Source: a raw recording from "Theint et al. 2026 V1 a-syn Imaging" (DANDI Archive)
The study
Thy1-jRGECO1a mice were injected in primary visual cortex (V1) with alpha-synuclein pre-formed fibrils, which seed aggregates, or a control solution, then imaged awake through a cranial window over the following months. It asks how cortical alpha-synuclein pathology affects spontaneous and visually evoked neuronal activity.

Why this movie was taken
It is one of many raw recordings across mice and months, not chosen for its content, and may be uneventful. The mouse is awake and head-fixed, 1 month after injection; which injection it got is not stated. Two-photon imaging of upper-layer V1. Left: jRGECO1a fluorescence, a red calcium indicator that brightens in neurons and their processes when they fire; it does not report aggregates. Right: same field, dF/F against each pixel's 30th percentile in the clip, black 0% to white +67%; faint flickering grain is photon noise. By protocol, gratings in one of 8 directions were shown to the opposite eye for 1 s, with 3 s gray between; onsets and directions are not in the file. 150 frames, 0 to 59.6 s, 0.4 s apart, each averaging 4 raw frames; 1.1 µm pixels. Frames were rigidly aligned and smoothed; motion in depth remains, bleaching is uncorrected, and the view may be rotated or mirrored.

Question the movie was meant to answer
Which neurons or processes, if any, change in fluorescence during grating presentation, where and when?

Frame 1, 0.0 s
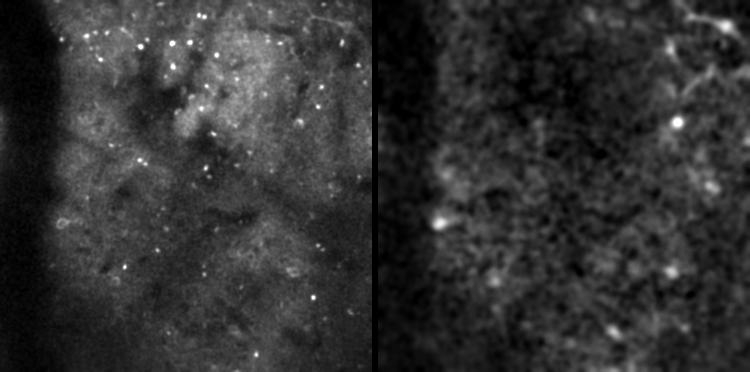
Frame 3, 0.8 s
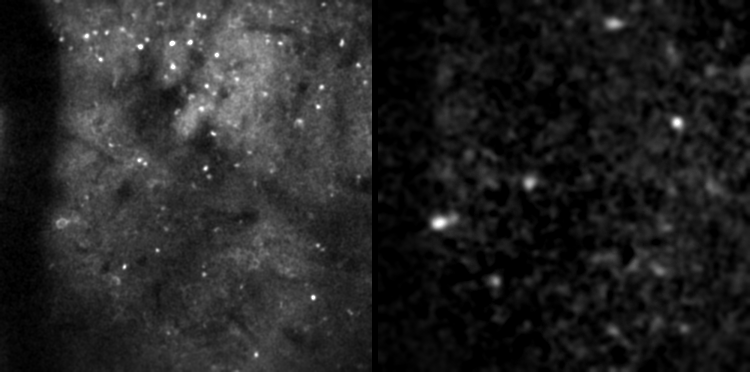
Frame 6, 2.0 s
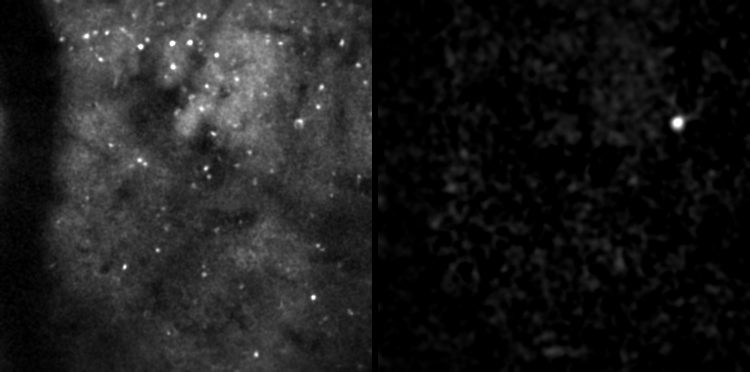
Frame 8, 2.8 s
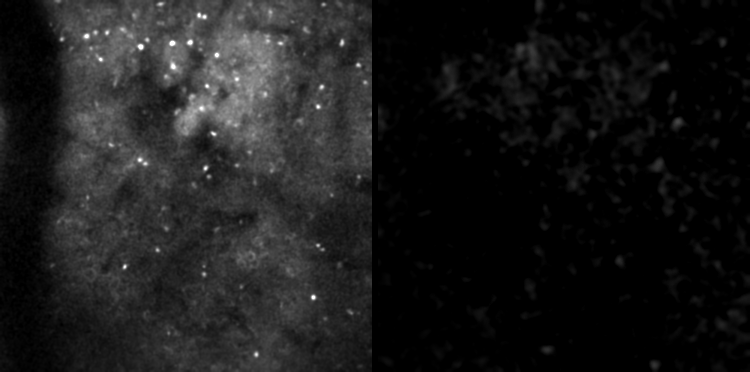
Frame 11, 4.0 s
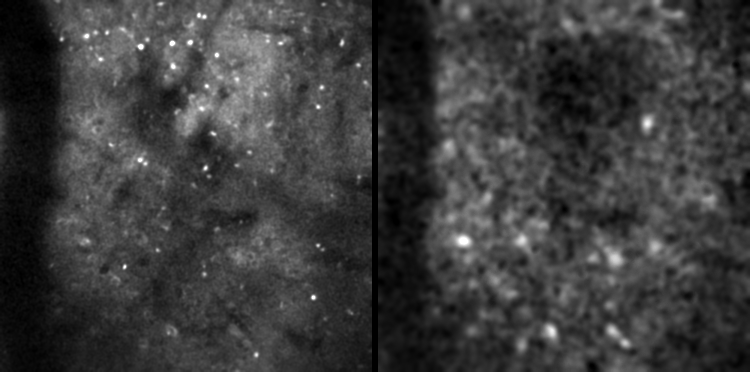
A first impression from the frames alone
The set of active cells repeats after 32 s, including the cells that outlast each bout. Seen: broad rises come near every multiple of 4 s, and bouts 32 s apart share their leading cells (0/32, 4/36, 8/40, 12/44, 16/48, 20/52 s; earlier notes). The repeat extends to the fading phase. The same column of lower-field spots and band-side source mark 12.4 and 44.4 s. A pair of lower-field spots remains at 16.8 and at 49.2 s. Two bodies near the lower edge remain at 4.8 and 37.2 s. Known: eight directions at 4 s each take 32 s. Inference: both the identity of the neurons and how long each stays active depend on direction, with directions in a fixed order. If the order is fixed, the next stimulus is predictable to the mouse, which matters for reading activity between gratings.

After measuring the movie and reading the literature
Visual cortex activity repeats every eight gratings
In this mouse many of the same brain-cell signals light up again eight bouts (32 seconds) later, as expected if eight grating directions were shown over and over in one fixed order, though no stimulus log was available to prove it.

The test that would settle the cause, comparison with the stimulus log, cannot be run, because grating onsets and directions are not in the file.

Neurons in mouse visual cortex are tuned to the orientation and direction of moving gratings. If eight directions are shown in a fixed cycle, one every 4 s, each tuned set should return after 32 s. That pattern is seen here. The field brightens every 4 s, and maps with diffuse neuropil removed are most alike at 32 s. At 0, 0.4 and 0.8 s of each bout, the map eight bouts away was the best match in 13 of 14 comparisons, drawn from seven bout pairs (p=0.0002). Among the strongest sources all seven pairs match, with mean correlation 0.60. Of 87 sources that could be tested singly, 36 had their two best bouts exactly eight apart, against 7% expected; the other 51 did not. The named spots are visible, though two of the tail examples are 32.4 s apart.

Processing did not make the repeat. Motion is below half a pixel and regressing it out changes nothing, and plain fluorescence without baseline or detrending shows the same. Averaging four frames and cutting a 60-s excerpt cannot create a match at only one lag, but the excerpt allows only seven pairs.

The same mouse repeats it at three and five months, perhaps in the same order. Three other mice are weak: 32 s is not their best lag, and one shows nothing source by source (9 of 130). The claim therefore covers mouse 13.

That duration of activity depends on direction is not established. Fading frames repeat mainly because the same cells are still bright: strong at 0.8 s, weak at 1.2 s, gone by 2 s. After regressing out the peak, 32-s structure remains at 0.8 s in this movie, but is slight or absent at three months and absent at five; within-cell tail-to-peak ratios are not significantly more alike at 32 s. With indicator half-decay of 110-180 ms, signal at 0.8 s may be late firing, yet the grating may still be on.

A fixed order would make the next grating predictable, and predictable sequences alter V1. Evidence of anticipation is equivocal: single pre-onset phases are not significant, pooled they reach p=0.028 here but not at three or five months, and early onsets could explain it.

The nearest paper opened reports direction-tuned cells in the same indicator line. What is added is only a practical inference: the stimulus order appears fixed in this mouse's recordings. The source paper could not be read.

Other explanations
1. Motion, focus or splicing with 32-s period: about 1%. 2. Baseline or detrending artefact: against, plain fluorescence gives it too; under 1%. 3. One pattern evoked by every grating: the mean map was removed and only lag 8 stays positive through 0-0.8 s; 1%. 4. Internally generated 32-s sequence: cannot be excluded without a log, but unneeded; 1-2%. 5. For the tail, carry-over from the peak. After regressing two peak frames, +0.8 s keeps 32-s structure here (0.182-0.184, p=0.0002), but +1.2 s does not reach significance (0.007, p=0.053; 0.005, p=0.066; -0.003, p=0.10 with three peak frames, though +1.6 s gives 0.030, p=0.034, uncorrected). At 3 months, correctly placed after that movie's later peak, it is 0.013 (p=0.0097) then -0.069 (p=0.49), and null with three peak frames (p=0.18, 0.26). At 5 months none (p=0.15, 0.59). Within-cell tail/peak ratios are not significantly more alike at 32 s in any session (main p=0.19, 0.52). The grating may still be on at +0.8 s. 6. Anticipation: single pre-onset phases p=0.09-0.14, pooled 2.8-3.6 s -0.012, the highest lag, p=0.028; not repeated at 3 or 5 months (p=0.062, 0.13). Early onset falling within the 3.6-s frame would also give this.

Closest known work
PMC6181368 (opened) is nearest: Thy1-jRGECO1a V1, eight grating directions, tuned subsets of cells, single trials overlaid; half-decay 110-180 ms. Differs: anaesthetised, no analysis of order or lag. What is left as new: only that this recording's stimulus order appears fixed. PMC9981605 (opened): random against rotating orientations in mouse V1; predictability alters gain; 4 Hz, designed violations. PMC10849505 (opened): trained fixed sequences in V1 L2/3, temporal structure in gray periods. PMC8397766 (abstract only): grating responses stable across sessions.

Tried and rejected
Duplicate frames; XY motion, focus and baseline as causes; 16 s as the main period (lag 4 at most 0.031); within-cell tail/peak ratio specificity; a robust 32-s-specific tail beyond 1.2 s. Discarded as evidence: my first 3-month tail numbers (0.132 and 0.088 in a check, and the 3-month rows of), because they were placed on that movie's response peak; a check replaces them. Raised lags 3 and 5 were not interpreted, since detrending depresses lags 1 and 2.

